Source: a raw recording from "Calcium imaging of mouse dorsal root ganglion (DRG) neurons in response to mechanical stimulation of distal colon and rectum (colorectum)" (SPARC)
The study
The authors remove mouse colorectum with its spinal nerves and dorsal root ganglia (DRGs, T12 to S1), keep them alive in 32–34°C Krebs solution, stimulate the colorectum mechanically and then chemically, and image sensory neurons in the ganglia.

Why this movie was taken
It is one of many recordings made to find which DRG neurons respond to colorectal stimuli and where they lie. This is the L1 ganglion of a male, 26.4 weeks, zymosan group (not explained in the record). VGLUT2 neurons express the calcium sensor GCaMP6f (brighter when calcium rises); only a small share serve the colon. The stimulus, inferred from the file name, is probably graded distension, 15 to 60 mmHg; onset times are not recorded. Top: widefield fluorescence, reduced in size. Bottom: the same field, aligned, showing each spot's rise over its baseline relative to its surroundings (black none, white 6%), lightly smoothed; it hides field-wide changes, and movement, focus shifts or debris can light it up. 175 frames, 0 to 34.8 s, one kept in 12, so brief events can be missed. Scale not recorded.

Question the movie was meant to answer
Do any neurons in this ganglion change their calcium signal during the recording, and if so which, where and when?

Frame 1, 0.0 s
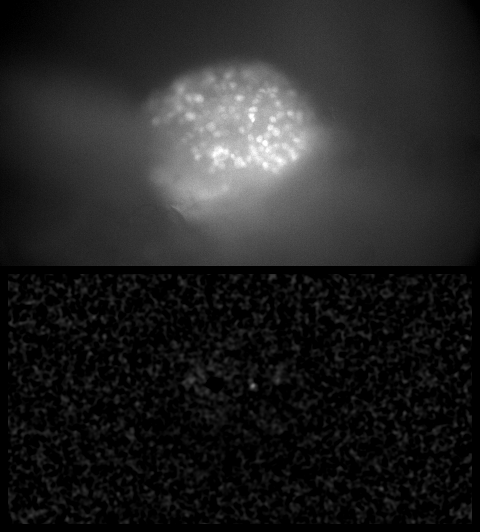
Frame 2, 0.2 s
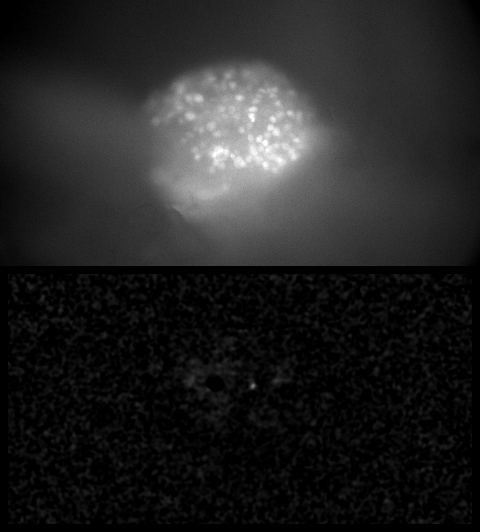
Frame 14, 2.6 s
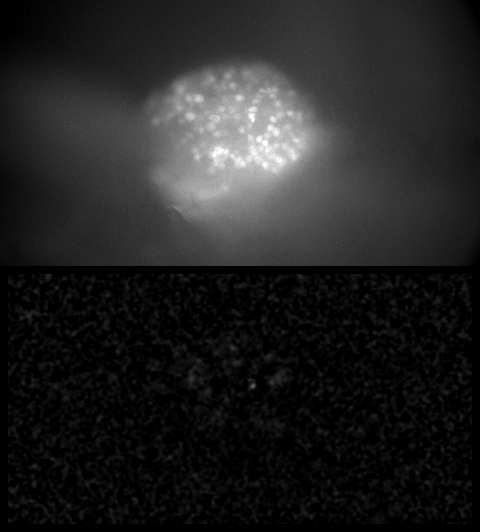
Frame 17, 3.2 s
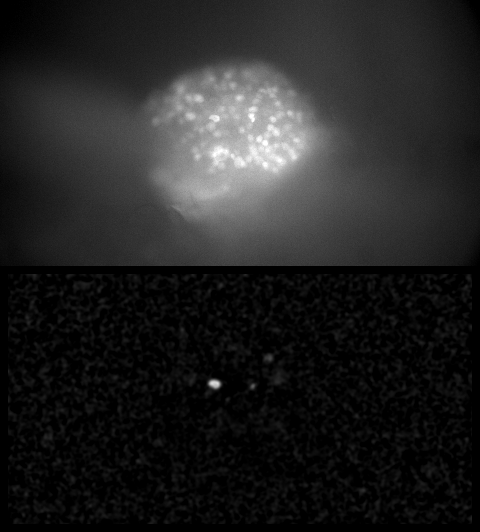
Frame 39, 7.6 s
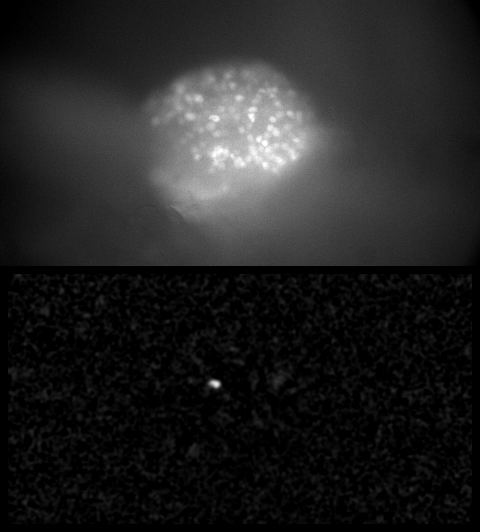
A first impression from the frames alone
A bright neuron cycles down, up and down, with its falls near the rises of other cells. Seen: it is raised at 0 to 3.2 s, is lost between about 3.8 and 9.8 s, returns from about 10.4 s, holds to about 19 s, then loses more than half of its brightness above its surroundings by about 29 s. Touching cells hold steady. The first loss coincides with the first neuron's peak, and the final fall starts just before the second neuron appears. Inference: tonic discharge that pauses, a cell unloaded by a stimulus that excites others, or inhibition within the ganglion. Known: DRG somata can respond to GABA, so local inhibition is possible, but two coincidences are weak evidence.

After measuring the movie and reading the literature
A bright sensory neuron dims, recovers, then goes dim
One bright nerve cell in a mouse spinal ganglion dims slightly, recovers and then loses about half of its extra brightness while its neighbours stay steady; no test here shows the cause, but a cell that was already active and slackened fits better than one switched off by the other cells that lit up.

What cannot be said comes first: there are no spikes, no recorded stimulus times, no drug block and no second in-focus trial of this cell, so the cause of its changes is untested.

What is seen is solid. The lower soma of the central pair dims by about 7 of 48 grey levels between roughly 2 and 9 s, is back within a level or so by 17-18 s, and ends at 45% of its starting height. It is the only large fall in this ganglion in a search that also recovers the three known risers. Never-saturated pixels agree, with smaller changes. The first 'loss' is only 13-14%, exaggerated by the lower panel's cut-off, and the final loss passes one half at about 31-32 s, not 29 s. Keeping one frame in 12 and clipping can hide spikes and shrink early changes but cannot create this course.

The preferred reading is a neuron already active at the start whose discharge slackened, resumed and slackened again. Recovery excludes bleaching and simple decay. Local sharpness with responders masked is unrelated to the first dip (r -0.02) and drifts only 3.5% by the end, though it correlates with the late fall (0.52).

Tissue displacement suggests four steps starting near 5.8, 12.6, 18.8 and 25.8 s, in line with the published protocol. The first fall starts at 2.2 s, before displacement, and recovers during steps 1-2. The late slide begins near step 3 and steepens near its end, which speaks for some influence of pressure and is not excluded.

Inhibition by responders is unlikely. In its favour, the first fall and cell 1's rise both break at 2.2 s. Against it, the late slide precedes cell 2's rise, the dip recovers while cell 1 is bright, and both coincidences would arise by chance 7-12% of the time.

Among five other movies, one L5 cell of the same mouse shows a down-up-down course beside steady neighbours, though its recoveries lie near field jumps. A T12 spot declines from the first frame without recovery, which favours decay after earlier activity. Three other movies show no such fall. So this is two cells with recovery and one without, in one mouse, not a class.

The nearest opened paper, PMC11017743, shows ganglion neurons whose raised calcium falls when ongoing activity is silenced. PMC6513768 reports return to baseline within 1-2 s, faster than these falls, so gradual slowing or slow clearance must be assumed. The source paper, in the passages read, scores increases and mentions no decreases. This is a new case of a known kind.

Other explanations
1. Suppression or unloading by distension (about 18%). For: the late slide and steep fall bracket step 3 and continue through step 4; L5 and T12 also decline over the run, with T12 steepest at 5.0-5.6 s, near its displacement at 5.2 s. Against: the first L1 fall precedes displacement and recovers in steps 1-2; T12 falls from frame 1; L1 and L5 timing differ (r 0.66 mostly reflects shared decline). A valve event before displacement cannot be excluded.
2. Decay after activity before the recording (about 18%). For: the first responder decays over 30 s; the T12 spot falls from 31 to about 10 in 10 s without recovery. Against: recovery and accelerating late fall need renewed firing as well.
3. Inhibition by the responders (about 4%). For: first fall and cell 1's rise both break at 2.2 s; GABA signalling in DRGs is published. Against: the late slide precedes cell 2's rise (21.8 s); the dip recovers while cell 1 is bright; cell 1 is 38 px away while nearer cells are steady. Chance coincidence of both falls within 1.5-2 s of a rise is 7-12%. No blocker was tested.
4. Optical artefact (about 5%). For: whole-frame sharpness correlated at -0.54 over frames 1-100; with responders masked it drifts down 3.5% and correlates at 0.52 with the cell over frames 96-175. Against: with responders masked r is -0.02 over frames 1-95; a 3.5% drift is too small for a 55% loss confined to one soma; the cell does not follow the 25.8-30.4 s displacement.

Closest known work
Nearest opened paper: PMC11017743 (passages): spontaneously active DRG neurons seen with GCaMP6s in inflamed mice; lidocaine on the nerve silences them and reveals a lower true baseline. Same: raised calcium from ongoing activity that falls when activity stops. Differs: L4, paw, drug block. Left as new here: only a spontaneous down-up-down course in single L1 and L5 neurons of a gut-attached preparation.
PMC6513768 (passages): same kind of preparation; GCaMP6f sums above 0.5 Hz and usually returns to baseline in 1-2 s, which is faster than the falls here and so partly against a sudden stop of firing.
PMC5409786 (passages): GABA release and proposed inhibition of neighbouring fibres in DRGs; no pause of one imaged neuron as neighbours fire in the passages seen.
PMC10549771 (passages): loss of parvalbumin neurons raises DRG calcium responses; population effect.
PMC9847955, PMC12444853 (abstracts in search only): filtering of spikes in the DRG.
PMC5106201 (passages): increases only in passages seen.

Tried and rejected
Motion and drift: do not explain it. Masking responders from the surround: dip persists, so the reader's refuter is not met. Never-saturated pixels: same shape, smaller. First cell search: incomplete, replaced by a pixelwise search that finds all four known cells; that search added the T12 spot. T12 tracked without registration was not decisive: the 7-px window may include a neighbouring bright spot (falls only 29 to 22). Second L1 file as a simultaneous plane: rejected, step times and displacement differ and cell 2 is absent. L5 correlation as stimulus locking: rejected. Excerpting: one frame in 12 was kept and the top panel is reduced to 8 bits with clipping; this can hide spikes and shrink early changes, but cannot create a one-soma change lasting seconds. The lower panel's baseline and cut-off did exaggerate the first loss. Motion estimates in T12, T13 and L5 are noisy. One script failed and was redone.

